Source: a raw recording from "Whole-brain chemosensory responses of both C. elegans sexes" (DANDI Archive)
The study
Adult hermaphrodites and males (NeuroPAL strain with GCaMP6s in all neuronal nuclei) are held in a U-shaped microfluidic trap so head and tail share one field. Food, pheromone, odour, salt, osmotic and toxic cues flow past the nose in random order, each for 15 s followed by 45 s of buffer. The collection was made to compare chemosensory responses across the brain between the sexes.

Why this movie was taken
It is one recording of many, not chosen for what it shows, and may be uneventful. One adult hermaphrodite (20220630_h2) gets its first presentation of 800 mM sorbitol (osmotic stress) in this recording, from 15.4 to 30.5 s, with buffer before and after. Left panel: whole field, head on the right (nose up), tail on the left, mid-body out of view; green is GCaMP6s (brighter means more calcium), magenta a calcium-insensitive red marker of neuronal nuclei. Small specks along the body can be gut autofluorescence. Right panel: the same head enlarged 2x, GCaMP6s alone in gray. Spinning-disk volumes, maximum projection of 23 planes, so depth is lost; 160 frames, about 0.38 s apart, 0 to 59.77 s; 0.4 µm per pixel (left panel). Contrast is fixed; motion and bleaching are uncorrected.

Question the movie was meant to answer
Does calcium in head or tail neuronal nuclei change around sorbitol delivery or its removal, and if so where, when and in which direction?

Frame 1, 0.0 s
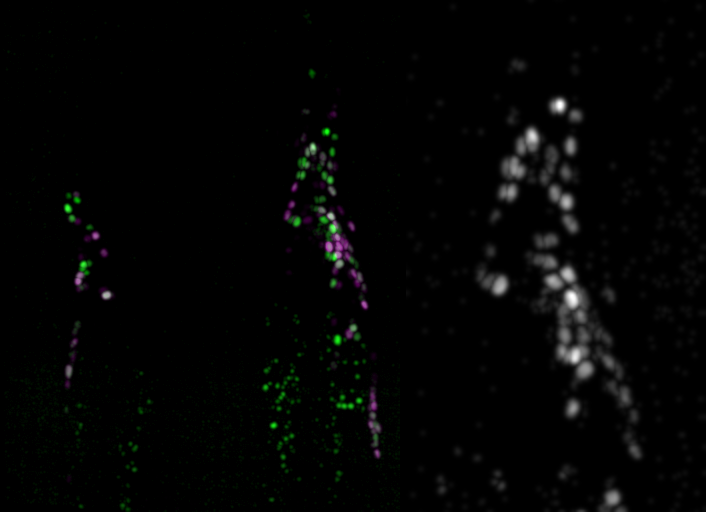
This is the nervous system of an adult hermaphrodite, 302 neurons in all, with most cell bodies packed into head and tail ganglia. The head neurons lie in files flanking the pharynx, then a dense cluster farther back, with a sparser chain trailing toward the body that is probably the retrovesicular ganglion and anterior ventral cord. The relatively nucleus-poor stretch between probably holds the nerve ring, where these cells synapse. The tail shows smaller clusters, likely lumbar and preanal ganglia.

In earlier work, hyperosmotic stress at the nose excites the amphid nociceptor ASH through the TRPV channels OSM-9/OCR-2; ASH then drives backward-command interneurons such as AVA, producing avoidance. The 800 mM sorbitol will test that pathway and whatever it recruits, including tail cells reached only through the circuit if the stimulus stays at the nose.

The worm is now in buffer, before any sorbitol in this recording. GCaMP6s is uneven: a few head nuclei and some in the tail are bright, while others show mainly the calcium-insensitive marker. One frame cannot separate ongoing activity from differences in resting calcium or expression, so this is only the baseline. The scattered specks along the body are probably gut granules, not neurons.

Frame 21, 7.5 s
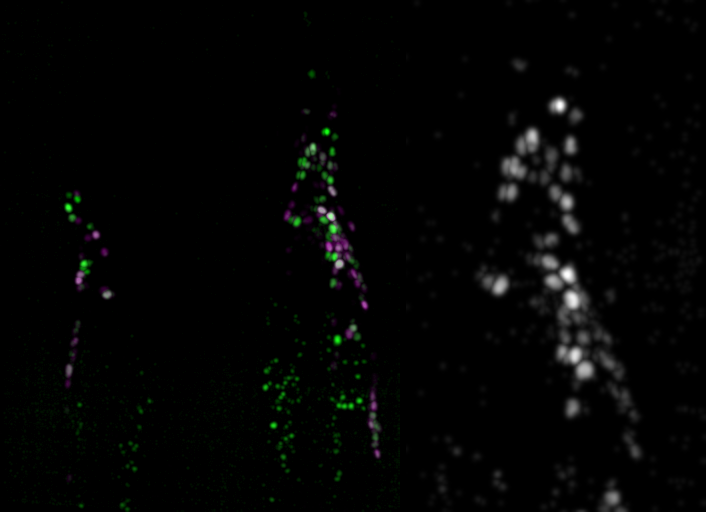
A small group of head neurons raises its calcium while neighbours lower theirs, all in buffer and well before sorbitol arrives, so this is spontaneous network activity. In the dense ganglion behind the probable nerve ring, the foremost nucleus of a bright anterior pair, one just ahead of it and one near the posterior end hold fairly steady for about 5 s, then brighten over the next 1 to 2 s. The hindmost neuron of the anterior head file starts to rise with them. Several mid-ganglion nuclei, the trailing file and a tail nucleus set apart from its cluster dim from about 4.5 to 6 s, so the falls begin as early as the rises or slightly before.

Nuclei stay in place and steady cells lie among the changing ones, which argues against bleaching or a focus shift. The nominally calcium-insensitive marker changes the same way in the same nuclei, so it probably carries some calcium signal and is not a neutral reference. In other immobilised worms, neurons pass through abrupt coordinated transitions read as motor commands (PMC6624016), with command cells such as AVA, AVE and RIM rising as forward-active cells such as AVB and RIB fall. This may be such a switch, but the cells are not identified here. Any sorbitol response must be judged against a baseline already in motion.

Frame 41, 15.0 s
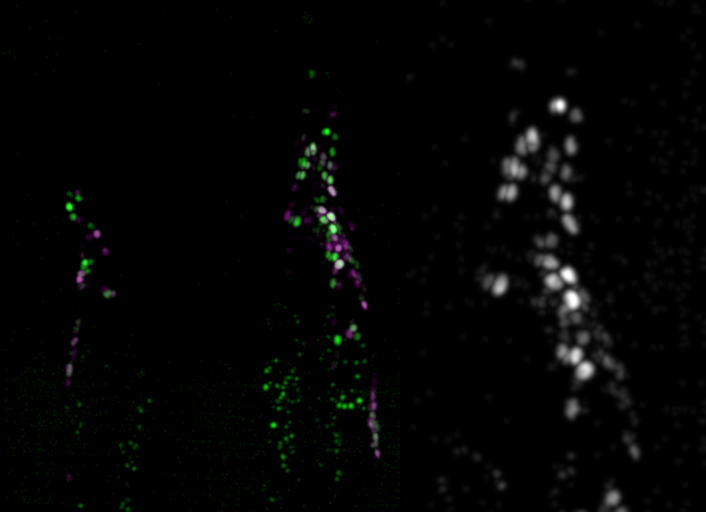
The network holds and deepens the state it switched into before 7.5 s. This is still buffer: the last frame falls just before sorbitol onset at 15.4 s. The anterior pair of the dense ganglion stays bright, close to the display ceiling, and the posterior nucleus climbs to about twice its starting level by 11 s, then levels off. The hindmost neuron of the anterior head file also more than doubles by about 14 s, so the state reaches beyond the dense ganglion. Mid-ganglion and trailing-file cells dim further. From about 10 s, neurons near the rear of both anterior files begin a slower rise.

Activity that rises over seconds and then plateaus fits the sustained command states known from other immobilised worms. Recurrent synapses and gap junctions probably help maintain it, though GCaMP6s and nuclear calcium lag and smooth the underlying activity. In the tail, the isolated nucleus falls to roughly 60% of its starting level while its neighbours stay steady, so a real calcium drop tied to the head state is more likely than a focus change. A small nucleus beside it brightens briefly at about 9 s and fades over the following seconds.

If the high cells belong to a backward-command circuit, sorbitol will arrive with that circuit already engaged, leaving less room for a visible rise.

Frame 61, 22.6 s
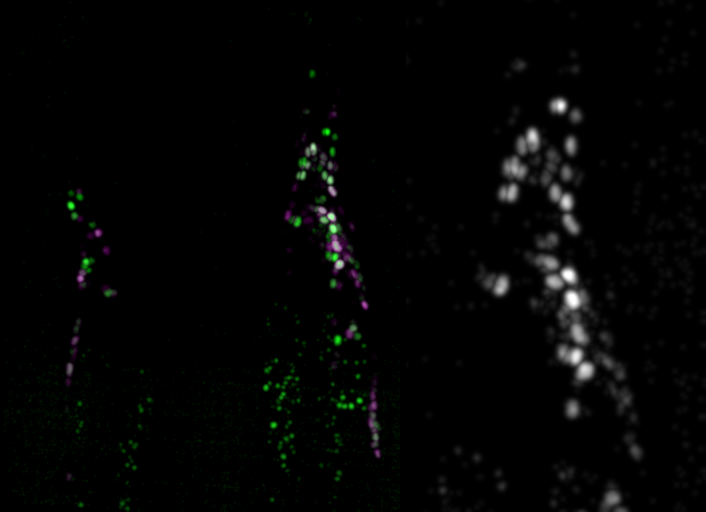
Two neurons in the middle of the dense ganglion respond in opposite directions soon after sorbitol onset at 15.4 s. One neuron, or two overlapping in projection, raises its calcium: it is still dim at 16.2 s, begins to brighten around 17 s, is half-way up by 18.8 s and reaches about five times its earlier level by 21 to 22.6 s. A dim neuron beside it, on the flank leading into the trailing file, starts to fall at about 16 s and has almost gone dark by 21 s. Nuclei around them hold their places, so a general shift or focus change is unlikely.

A rise within 2 to 3 s that persists during the stimulus would suit an osmosensory neuron such as ASH, whose cell body lies in this part of the head and which gives a strong response to rising osmolarity (PMC10050701). It could equally be a downstream interneuron. The falling cell behaves like one inhibited by the stimulus, directly or through the circuit. One presentation cannot separate these from spontaneous events.

The anterior pair and the posterior nucleus keep their high state. Neurons near the rear of both anterior files crest at about 21 s, some 40% above their early level, but that rise began before onset. In the tail, the isolated nucleus stays low and one clustered nucleus continues a slow fade that began at about 12 s.

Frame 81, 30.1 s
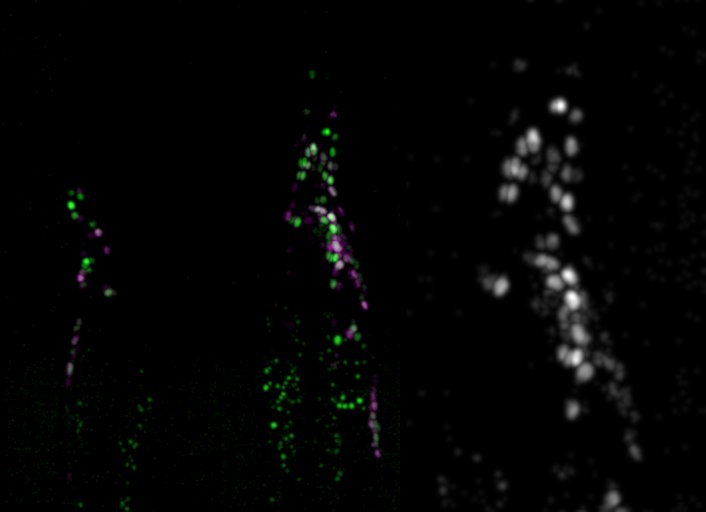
The command-like state that began before sorbitol starts to unwind while the stimulus is still on. The hindmost neuron of the anterior head file, already slipping by about 22 s, loses roughly a third of its signal. The posterior nucleus of the dense ganglion fades steadily, clearly by 25 to 26 s, and is also about a third lower by 30.1 s. The anterior pair stays bright, dimming slightly at most, and the nucleus just ahead of it begins to fall near 29 s. In the file trailing behind the ganglion, which dimmed as the state began, nuclei start to brighten from about 27 s.

These opposite changes fit a gradual shift back toward the earlier network state better than bleaching. Sorbitol may contribute, but such states also end spontaneously, and nuclear GCaMP6s would lag the real change.

A further neuron at the front end of the dense ganglion, next to the one ahead of the pair, roughly doubles at 23 to 25 s and peaks near 29 s. Starting some 8 s into delivery, it is more likely a delayed circuit response or spontaneous than a direct sensory one. The mid-ganglion signal that rose after onset remains up, and the flank neuron that fell stays dark. The rear anterior files fall back. The stimulus ends at 30.5 s, so none of this can be an off-response.

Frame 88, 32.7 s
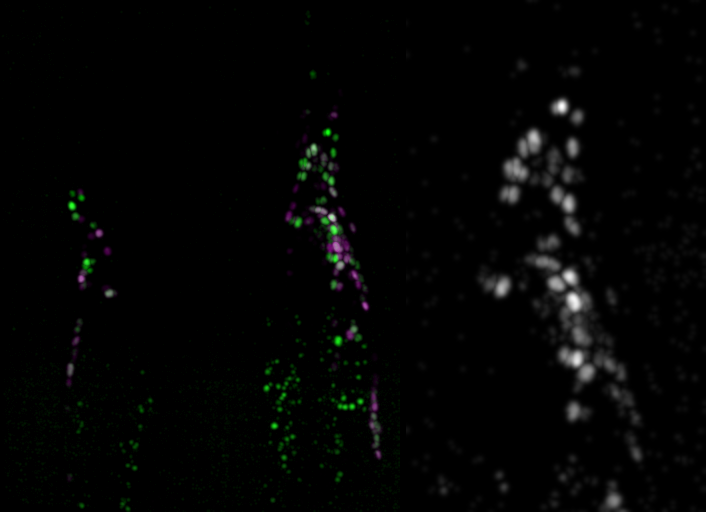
The mid-ganglion neuron (or overlapping pair) that became active after sorbitol onset loses its calcium signal as buffer returns. It is still mostly up at 30.8 s, just after the 30.5 s switch, visibly lower by 31.6 s and little more than half its peak by 32.7 s, while the bright nuclei just behind it stay much the same, which argues against a focus change.

Rising within seconds of onset, holding through delivery and falling soon after removal strengthens the case for a stimulus-linked response. This would suit a tonic osmosensory cell such as ASH, with calcium entry stopping and clearance following. An interneuron driven by it would look similar, so its identity stays open.

The flank neuron that went dark during sorbitol now begins to do the reverse: it starts to recover at about 31.5 to 32 s, an early off-going rise that mirrors its neighbour's fall. The isolated tail nucleus also brightens from about 30 s, but it tracks the head network state, which is still unwinding: the foremost of the anterior pair and the posterior nucleus dim further as the trailing file brightens.

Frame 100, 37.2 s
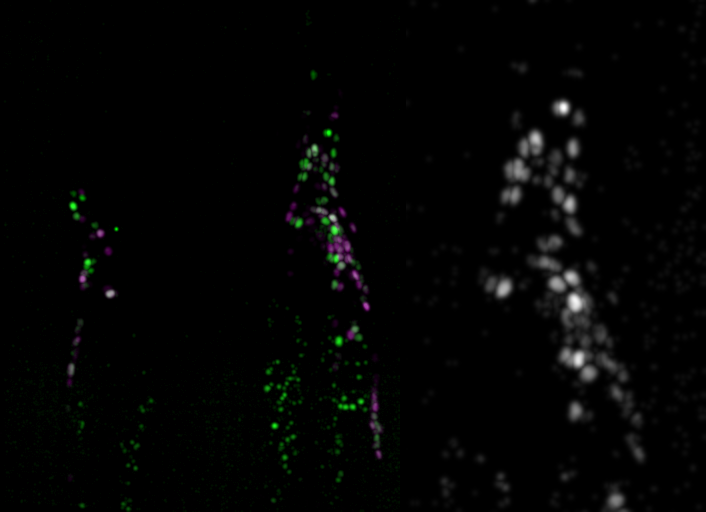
Two stimulus-linked neurons return toward their earlier levels in opposite directions. The mid-ganglion neuron (or overlapping pair) finishes losing its stimulus-period calcium: half gone at about 33 s, it is hard to tell from its dim neighbours by about 36 s. Its decline over roughly 5 s after the switch to buffer probably combines stimulus washout, calcium clearance and slow GCaMP6s decay, so the neuron itself may have fallen silent sooner. Beside it, the flank neuron that had gone dark during sorbitol recovers, half-way by about 33.7 s, and by 37.2 s is brighter than before the stimulus. A fall on delivery and a rise on removal is the course of an OFF cell, as described for other stimuli in other worms (PMC13661047), though disinhibition within the circuit would look the same. The worm shifts slightly at about 32.7 s, but the recovery begins before that and continues after it.

The earlier network state keeps unwinding. The foremost of the anterior pair is now clearly dimmer, by about a third from its plateau, while its partner stays bright; the posterior nucleus and the hindmost neuron of the anterior head file fall further. The isolated tail nucleus, low through sorbitol, climbs back most of the way with its neighbours steady, again opposite to the command-like cells.

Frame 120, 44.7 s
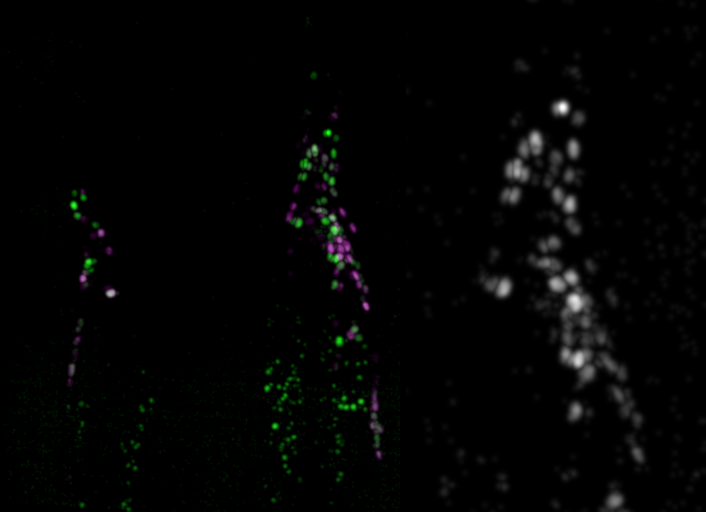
The network drifts further back toward its state before the switch seen at 7.5 s, now as a gradual recruitment of formerly quiet cells. Several dim nuclei in the middle of the dense ganglion, and along the file trailing behind it, begin to brighten at about 37 s, are half-way up by 39 to 41 s and stay up through 44.7 s. The command-like cells move the other way: the foremost of the anterior pair, the nucleus just ahead of it, the posterior nucleus and the hindmost neuron of the anterior head file all fade a little more. The bright nucleus beside the posterior one holds.

The middle cells and trailing file had dimmed as the command-like state began, so their recovery supports the unwinding described earlier. Starting about 7 s after sorbitol left, it is late for a direct sensory off-response and more probably reflects internal dynamics, though sorbitol may have influenced the timing. Faint nuclei also emerge on the outer flanks; steady bright cells among them make a focus change an unlikely cause.

The flank neuron that recovered after sorbitol holds its new level, slightly above where it began. The isolated tail nucleus reaches its starting brightness again, completing its return as the head state reverses.

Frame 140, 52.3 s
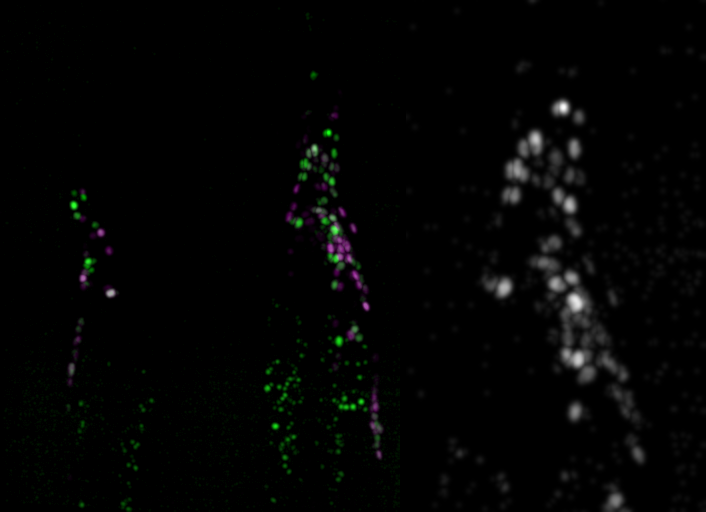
The network crests in its reversed state and begins to drift: from 14 to 22 s after sorbitol left, no neuron in the head or tail makes a large change in calcium. The recovered mid-ganglion cells peak at about 45 to 48 s and then slip, one of them by about a third by 52.3 s, with the trailing file falling by less. The foremost of the anterior pair and the posterior nucleus are slightly lower too, so the opposing group has not yet taken over. Unlabelled-by-change neighbours hold their brightness, so bleaching is a poor explanation for the loss in the middle cells.

The neuron (or overlapping pair) that was active during sorbitol shows no rebound, so its response appears confined to delivery and the few seconds after it. The flank neuron that fell during sorbitol stays near its recovered level, with no second change. Small or brief events could be missed in this projection.

The second nucleus of the anterior pair remains bright. It sits near the display ceiling when highest and has dropped by only about a fifth, so it takes a weaker part in the state than its partner, either through separate drive or because its resting signal is high. The isolated tail nucleus stays high, with at most a slight loss by the end.

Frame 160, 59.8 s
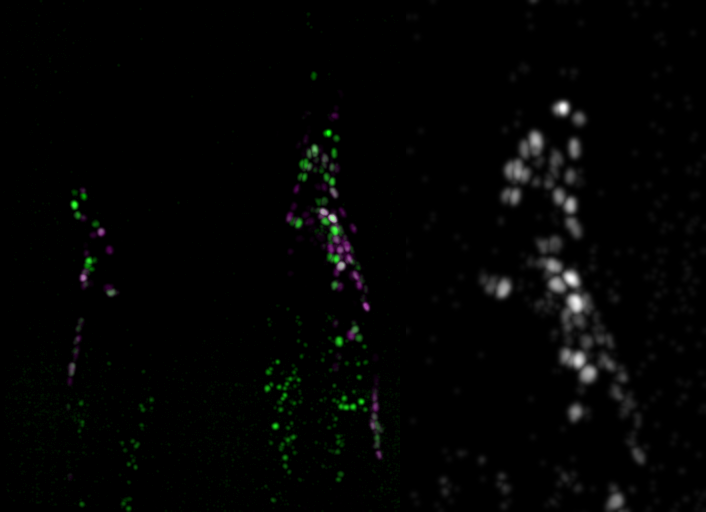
The command-like network state switches back on in buffer, about 25 to 29 s after sorbitol left. Several mid-ganglion and trailing-file nuclei lose calcium first, reaching half their fall at about 52 to 55 s. The foremost nucleus of the anterior pair, the one just ahead of it, the posterior nucleus and the hindmost neuron of the anterior head file then begin to brighten around 56 to 57 s. By 59.8 s the foremost pair member and the nucleus ahead of it are back near their earlier plateau, while the posterior and anterior-file cells have risen only part of the way. The partner, which had changed little, stays bright.

This repeats the opposed pattern seen before sorbitol, so it probably reflects recurrent internal dynamics rather than a delayed off-response. Loss of activity in one group a few seconds before the other rises would suit release from reciprocal inhibition between opposing motor circuits, though shared input could do the same. No mid-ganglion neuron rises as it did during sorbitol, which separates that response from this state and strengthens its link to the stimulus, though one trial cannot prove it.

The isolated tail nucleus dims again from about 54 s, as it did during the first episode, while its neighbours stay steady. It is probably coupled to the state, in opposition to the command-like cells.

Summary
Sensory neurons at the nose feed interneurons that, in earlier work on immobilised worms, switch between opposing motor-command states even without a stimulus. Here small, stimulus-timed signals ride on top of such switching. In buffer, from about 5 to 7.5 s, nuclei at the front and rear of the dense ganglion and the hindmost neuron of the anterior head file gained calcium while mid-ganglion, trailing-file and one tail nucleus lost it; this state held through 15 s. After sorbitol arrived (15.4 s), one mid-ganglion neuron, or an overlapping pair, rose about fivefold from about 17 s, stayed up through delivery, and fell to near baseline by 36 s. A dim flank neuron beside it did the opposite, falling from about 16 s and recovering from about 32 s. The earlier state unwound from about 22 to 26 s, with opposed cells recovering through 44.7 s. They slipped again by 52 to 55 s, and the state returned from about 56 s.

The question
Partly answered. One mid-ganglion head neuron or overlapping pair increased its calcium during sorbitol: dim at 16.2 s, half-way up by 18.8 s, still up at 30.8 s, half down by 33 s and near baseline by 36 s. Its timing fits a sustained response, perhaps ASH. A flank neuron beside it decreased during delivery and rose at removal, half-way back by about 33.7 s and ending above its earlier level. A front-end neuron doubled from about 23 s, late enough to be indirect or spontaneous. One trial cannot exclude coincidence and no cell is identified. The unwinding of the command-like state and the later recoveries may be internal dynamics. No tail nucleus showed a clear response locked to delivery or removal; the isolated one fell before onset and followed the network state. The nominally calcium-insensitive marker rises and falls with GCaMP6s in the same nuclei, often more strongly, so crosstalk or exchanged channels are likely and it cannot serve as a reference. Weak or overlapping responses could be missed.

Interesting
1. The opposed pattern of 15.0 s returns at 59.8 s, both times in buffer, and the second time the falling cells lead the rising ones by about 3 s. It probably reflects a recurrent command state. I am fairly sure of the repetition, less of the meaning. NeuroPAL identification and correlation across the full recording, including buffer-only periods, would test it.

2. The isolated tail nucleus is bright at 0 and 44.7 s but falls to about half or less at 22 s and again by 59.8 s, opposite to the command-like cells, while its neighbours hold steady. It is probably a tail neuron coupled to the brain-wide state. Confidence is moderate, from two episodes. Identifying it, then silencing the head command neurons, would test the link.

3. The flank neuron mirrors the sorbitol-activated one. It could be an OFF sensory cell or one inhibited by the circuit. Flank neurons in another hermaphrodite given sorbitol, and in one given a weak odour, also fell during delivery, so the response may not be specific to osmotic stress. Confidence is good for the timing and low for the cause. Identifying the cell and adding buffer-to-buffer switches would separate solution exchange from chemistry.

